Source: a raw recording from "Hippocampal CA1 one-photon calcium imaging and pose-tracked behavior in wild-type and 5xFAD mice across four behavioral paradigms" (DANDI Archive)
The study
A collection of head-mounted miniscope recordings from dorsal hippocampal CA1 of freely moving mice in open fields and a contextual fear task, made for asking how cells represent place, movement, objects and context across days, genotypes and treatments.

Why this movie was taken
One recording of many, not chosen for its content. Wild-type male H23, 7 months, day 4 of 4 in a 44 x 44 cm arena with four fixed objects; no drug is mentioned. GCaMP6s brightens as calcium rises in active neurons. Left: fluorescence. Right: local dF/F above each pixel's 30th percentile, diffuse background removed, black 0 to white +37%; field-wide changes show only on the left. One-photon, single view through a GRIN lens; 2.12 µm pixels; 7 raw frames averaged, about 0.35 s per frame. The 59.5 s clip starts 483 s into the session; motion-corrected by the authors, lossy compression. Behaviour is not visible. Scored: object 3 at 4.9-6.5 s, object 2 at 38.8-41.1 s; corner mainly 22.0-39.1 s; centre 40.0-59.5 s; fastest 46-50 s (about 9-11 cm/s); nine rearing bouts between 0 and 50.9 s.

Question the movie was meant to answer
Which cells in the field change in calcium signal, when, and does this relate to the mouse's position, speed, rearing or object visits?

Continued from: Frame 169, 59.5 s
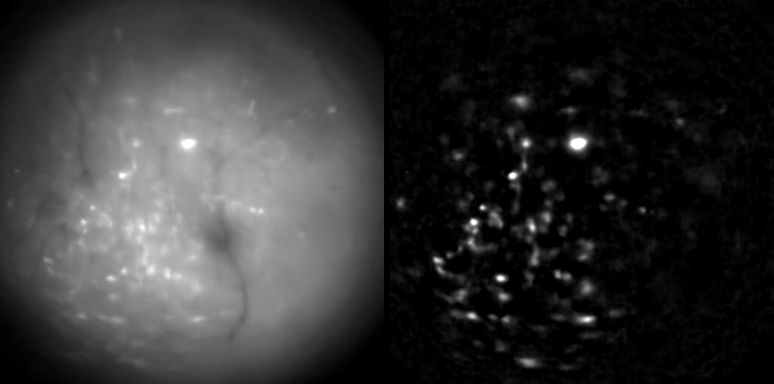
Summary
CA1 neurons fire in sparse, changing sets. GCaMP6s reports each burst as a fast calcium rise followed by a decay over seconds. In this movie the active set kept turning over: the activity pattern resembled itself well after 2 s (r about 0.7), weakly after 5 s (0.4) and not at all after 20 s. A soma beside the main vessel was active from 0 s and wound down after 5.0 s. Dense-cluster cells rose together near 8 s, then diverged. Cells near the outer thin vessel took over at 12-13 s and again at 19-21 s. Turnover continued through the corner stay (22.0-39.1 s).

From 32.6-33.3 s one neuron near that vessel lit, and it stayed raised to 59.5 s; its signal declined between about 40 and 49 s and then held. Many cells joined during the object 2 visit and centre entry (39.7-41.1 s). As the fastest running began, a second neuron appeared at 46.1 s. It levelled off at 48.9 s, dipped at 51.0 s, climbed well above that level by 52.4 s, after the run, and stayed high to the end. An outer soma, a lower-cluster soma and a lower-margin streak were also persistent late on. In-plane motion stayed small, but background and vessel sharpness fluctuated, so diffuse signals are less certain than compact somata.

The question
Partly. Which cells change, and when, is clear for compact somata: compare 0.0, 13.1, 39.3, 48.2 and 59.5 s. The relation to behaviour is not established. Objects: the short bar at 5.7-6.7 s during object 3 is a weak candidate, because the same site brightened at 48.5 s with no object; the recruitment at 39.7-41.1 s around object 2 overlaps leaving the corner and centre entry. A source across the main vessel, bright at 39 s, had already been active at 24-28 s without an object. Rearing: population activity did not differ in the nine bouts, and no more cells rose in repeated bouts than expected by chance, although the dominant neuron's onset fell inside one bout (32.2-34.0 s). Speed: new rises were slightly commoner at higher speed (r about 0.24), weak evidence with one main run. The dominant neuron's onset precedes object 2 and outlasts the corner stay, so neither alone explains it; the second neuron starts with the run but strengthens afterwards, arguing against speed alone. Exact position is not visible, so place tuning remains untested.

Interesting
1. Some sources stayed raised unusually long: the dominant neuron for about 26 s and one lower-margin streak for over 20 s, against longest episodes of about 12-14 s in a recording of the same mouse on day 1 and one of another wild-type mouse. The second neuron's 13 s is within that range. Prolonged firing is probable; interneuron identity (the CAG promoter is not restricted to pyramidal cells), an emerging place field, which can appear spontaneously even in familiar surroundings (PMC12483510), or slow calcium handling in an overexpressing cell are possible. The duration is clear, the cause uncertain. Unsaturated, deconvolved traces across the session, compared with tracked position, and cell-type labelling would test these.

2. Adjacent cells sometimes rose together and then diverged (8.1-10.6 s), or flared twice (40.0-42.9 s). Across the field, though, sources closer than about 25 µm were correlated (r about 0.2), those 25-40 µm apart hardly (0.05) and farther ones not at all. That short range suggests optical blending between overlapping somata more than shared input, and agrees with place cells lacking local clustering in two-photon work (PMC12933062). Source separation and two-photon imaging would settle it.

3. Raw background varied by about 23%, almost equally over the active cells and on the cell-poor side, with high points near 41 and 51 s. It tended to be higher at faster speeds (r about 0.5 over 2 s steps; similar, about 0.4, in this mouse on day 1, and 0.1 in another mouse), suggestive but not significant in any one clip. Neuropil activity, blood volume or tissue displacement could do this. A calcium-insensitive reference channel and head accelerometer would separate them.

